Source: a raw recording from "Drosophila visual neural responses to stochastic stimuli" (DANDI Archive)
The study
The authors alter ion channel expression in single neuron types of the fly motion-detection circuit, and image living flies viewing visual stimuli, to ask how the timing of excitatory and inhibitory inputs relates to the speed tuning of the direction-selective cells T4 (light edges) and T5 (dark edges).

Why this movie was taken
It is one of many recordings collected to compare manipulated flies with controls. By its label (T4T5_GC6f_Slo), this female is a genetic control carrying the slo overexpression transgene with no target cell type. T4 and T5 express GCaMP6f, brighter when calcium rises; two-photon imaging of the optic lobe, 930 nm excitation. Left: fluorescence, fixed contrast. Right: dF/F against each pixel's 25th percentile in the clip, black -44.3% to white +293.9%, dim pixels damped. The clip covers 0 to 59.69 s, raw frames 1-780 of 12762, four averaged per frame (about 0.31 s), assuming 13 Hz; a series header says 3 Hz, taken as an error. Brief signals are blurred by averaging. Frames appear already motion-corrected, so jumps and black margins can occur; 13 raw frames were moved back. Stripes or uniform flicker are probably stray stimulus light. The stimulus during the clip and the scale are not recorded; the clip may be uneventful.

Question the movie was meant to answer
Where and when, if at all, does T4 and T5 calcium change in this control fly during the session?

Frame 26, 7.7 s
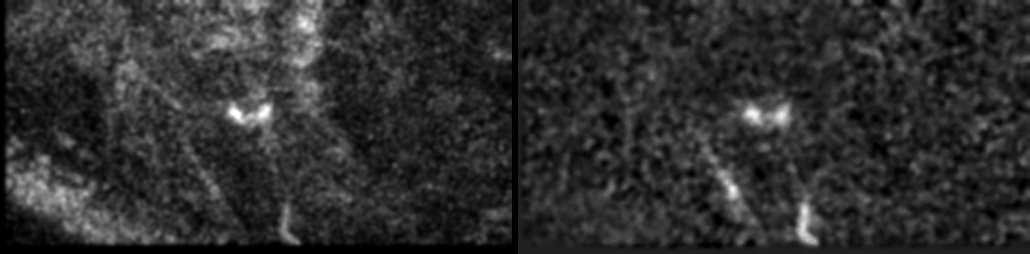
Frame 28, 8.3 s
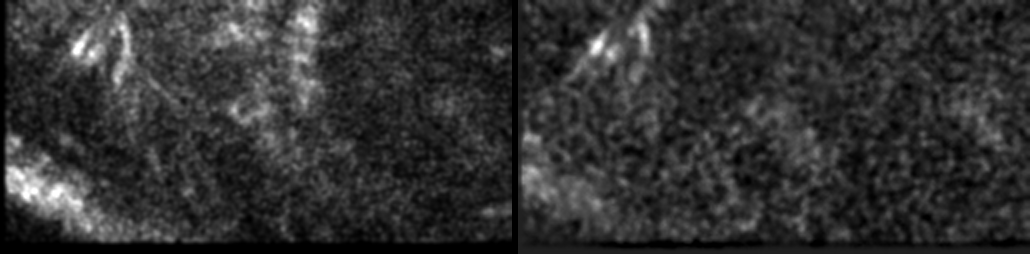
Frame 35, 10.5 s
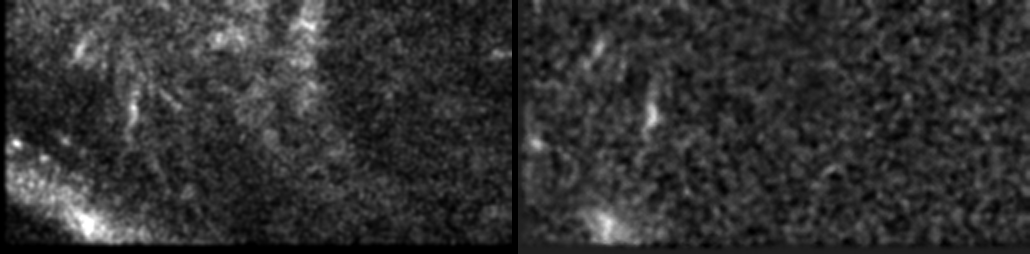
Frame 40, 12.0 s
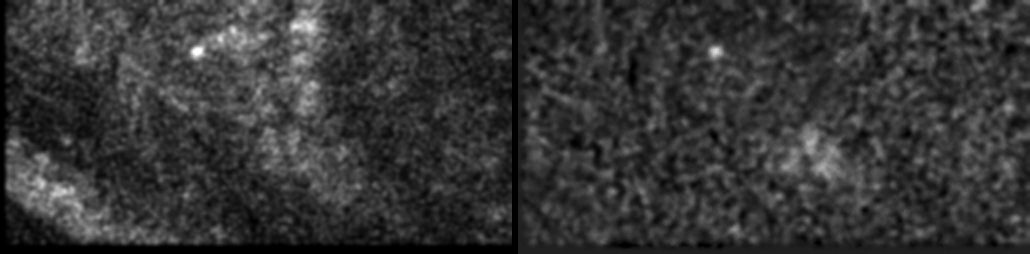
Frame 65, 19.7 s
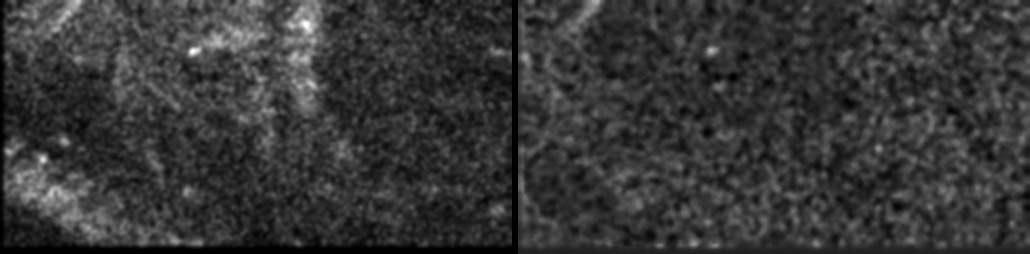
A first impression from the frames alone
The same ordered response recurs about every 24 s (near 7.7, 31.7 and 56.0 s). The lobed cluster and fine processes near it brighten at frames 26, 104 and 183, which are 78 and 79 averaged frames apart. Fork fibres and edge band follow each time (about 8.0-8.3, 32.6-32.9 and 57.5 s). The earlier notes linked the last two bouts but not the first. A near-constant interval suggests a repeating stimulus schedule. An intrinsic or behavioural rhythm is less likely because other control flies reportedly share bouts near 8, 32 and 56-57 s. Three occurrences are few, and the bouts differ in detail: there is no sweep across the far column in the first.

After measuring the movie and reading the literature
Repeating fly-neuron bouts track the visual display's cycle
Bursts of activity in this fly's motion-detecting cells return about every 24 seconds, in step with screen light that leaks into the picture, and four other flies (4 of 4 usable) respond at nearly the same times, so they are almost certainly answers to the visual display.

No stimulus log, full recording or source Methods could be examined, so the cause below is inferred.

Three times in the first minute a lobed patch of T4/T5 processes and the straight fibre below it brighten, followed by the fork fibres and the edge band. This holds in 3 of 3 bouts: the patch rises at 7.5, 31.5 and 55.9 s.

The description needs trimming. The patch also fires at 24.3 and 26.2 s without its companions, so only the joint pattern recurs every 24 s. The response is ordered but not stereotyped: the fork lags by 0.3, 1.2 and 1.75 s, and different columns take part.

The movie carries its own clue. A dark corner outside the tissue alternates between about 14 and 26 grey levels, starting to brighten near 7.7, 32.0 and 56.6 s and dimming at about 22.5-25 and 43-49 s. The step is similar in dim and bright pixels, as screen light leaking into the detector would be. The same wave appears in 3 of 4 usable other flies; the CT1-silenced fly does not show it.

Because that leak is itself periodic, it could have created a false recurrence. With uniform light filtered out, patterns still recur at 24.0-24.9 s in 5 of 5 flies, and activity is synchronous across them (mean r 0.36, p = 0.0002). All 15 of 15 expected bout windows exceed each fly's quiet level. Timing differs between flies by up to 1.8 s, and one fly is equally active at 50.5-55 s.

Could processing have made it? Averaging four raw frames and showing a 60 s excerpt blur events and limit us to three cycles, but cannot create synchrony between animals. Residual shifts are slightly larger during bouts (0.5 against 0.25 px), too small to double a local patch. The second-scale values rest on the assumed 13 Hz.

The gradual brightening and dimming, and activity travelling along the strip, suggest light edges and then dark edges, driving T4 and T5 in turn. That is untested, and the intermediate, presumed dark-edge bouts appear in only 7 of 10 windows. It fits practice: PMC13211874 opens T4/T5 recordings with light and dark edges in four directions, and PMC10522332 sorts T4 from T5 regions by such edges.

The stimulus-schedule interpretation is supported for these five flies, and the finding is ordinary. What remains is practical: leaked light gives an approximate stimulus clock.

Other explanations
Intrinsic or behavioural rhythm (3%): would not be phase-matched across 5 flies (p=0.0002) or to an empty corner. Motion or focus artefact (1%): jumps at 1.2-1.9 s do make a false bout, and residual shift is somewhat larger in bouts than outside (main 0.5 against 0.25 px; correlation with activity 0.22 main, 0.03-0.35 others). But a half-pixel shift in a 2x-enlarged picture cannot double a local patch, and the shape is that of fibres. Stray light as the whole cause (<1%): recurrence survives corner subtraction and band-pass; stray light does explain the slow baseline wave. Slow full-field ramps or another moving pattern in place of edges (about 20%): the light rises over 5-6 s and activity travels along the strip, which favours edges, but does not exclude these. Different sweep directions per cycle versus identical sweeps with changing fly state: unequal delays and regions favour different directions; not tested.

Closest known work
Nearest, opened: PMC13211874: T4/T5 recordings 'always started by showing ON and OFF edges moving into four directions', 20 deg/s, for ROI selection. Same: opening edge stimulus in T4/T5 imaging, which predicts alternating bouts over differing regions. Differs: another laboratory, no 24 s cycle given. Opened: PMC10522332: T4/T5 ROIs identified by light against dark edges; says filters kept stimulus light out of images, whereas a leak is seen here. Opened: PMC5582866: T4 responds to ON, T5 to OFF motion, with directional layers; session schedule not compared. Left as new: nothing biological; only a practical stimulus clock from leaked light.

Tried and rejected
Cluster trace alone as evidence for the period: rejected (events at 24.3 and 26.2 s). First pattern and synchrony tests could have been helped by the periodic stray light, so both were rerun after band-passing; the effect was smaller (synchrony 0.41 to 0.36; main similarity 0.078 to 0.047) but held. Calibrating 13 against 3 Hz: impossible without a known stimulus period. CT1-TNT fly for background phase: no match. Fly 15982675: unusable from about 30 s. First background plot failed, redone.

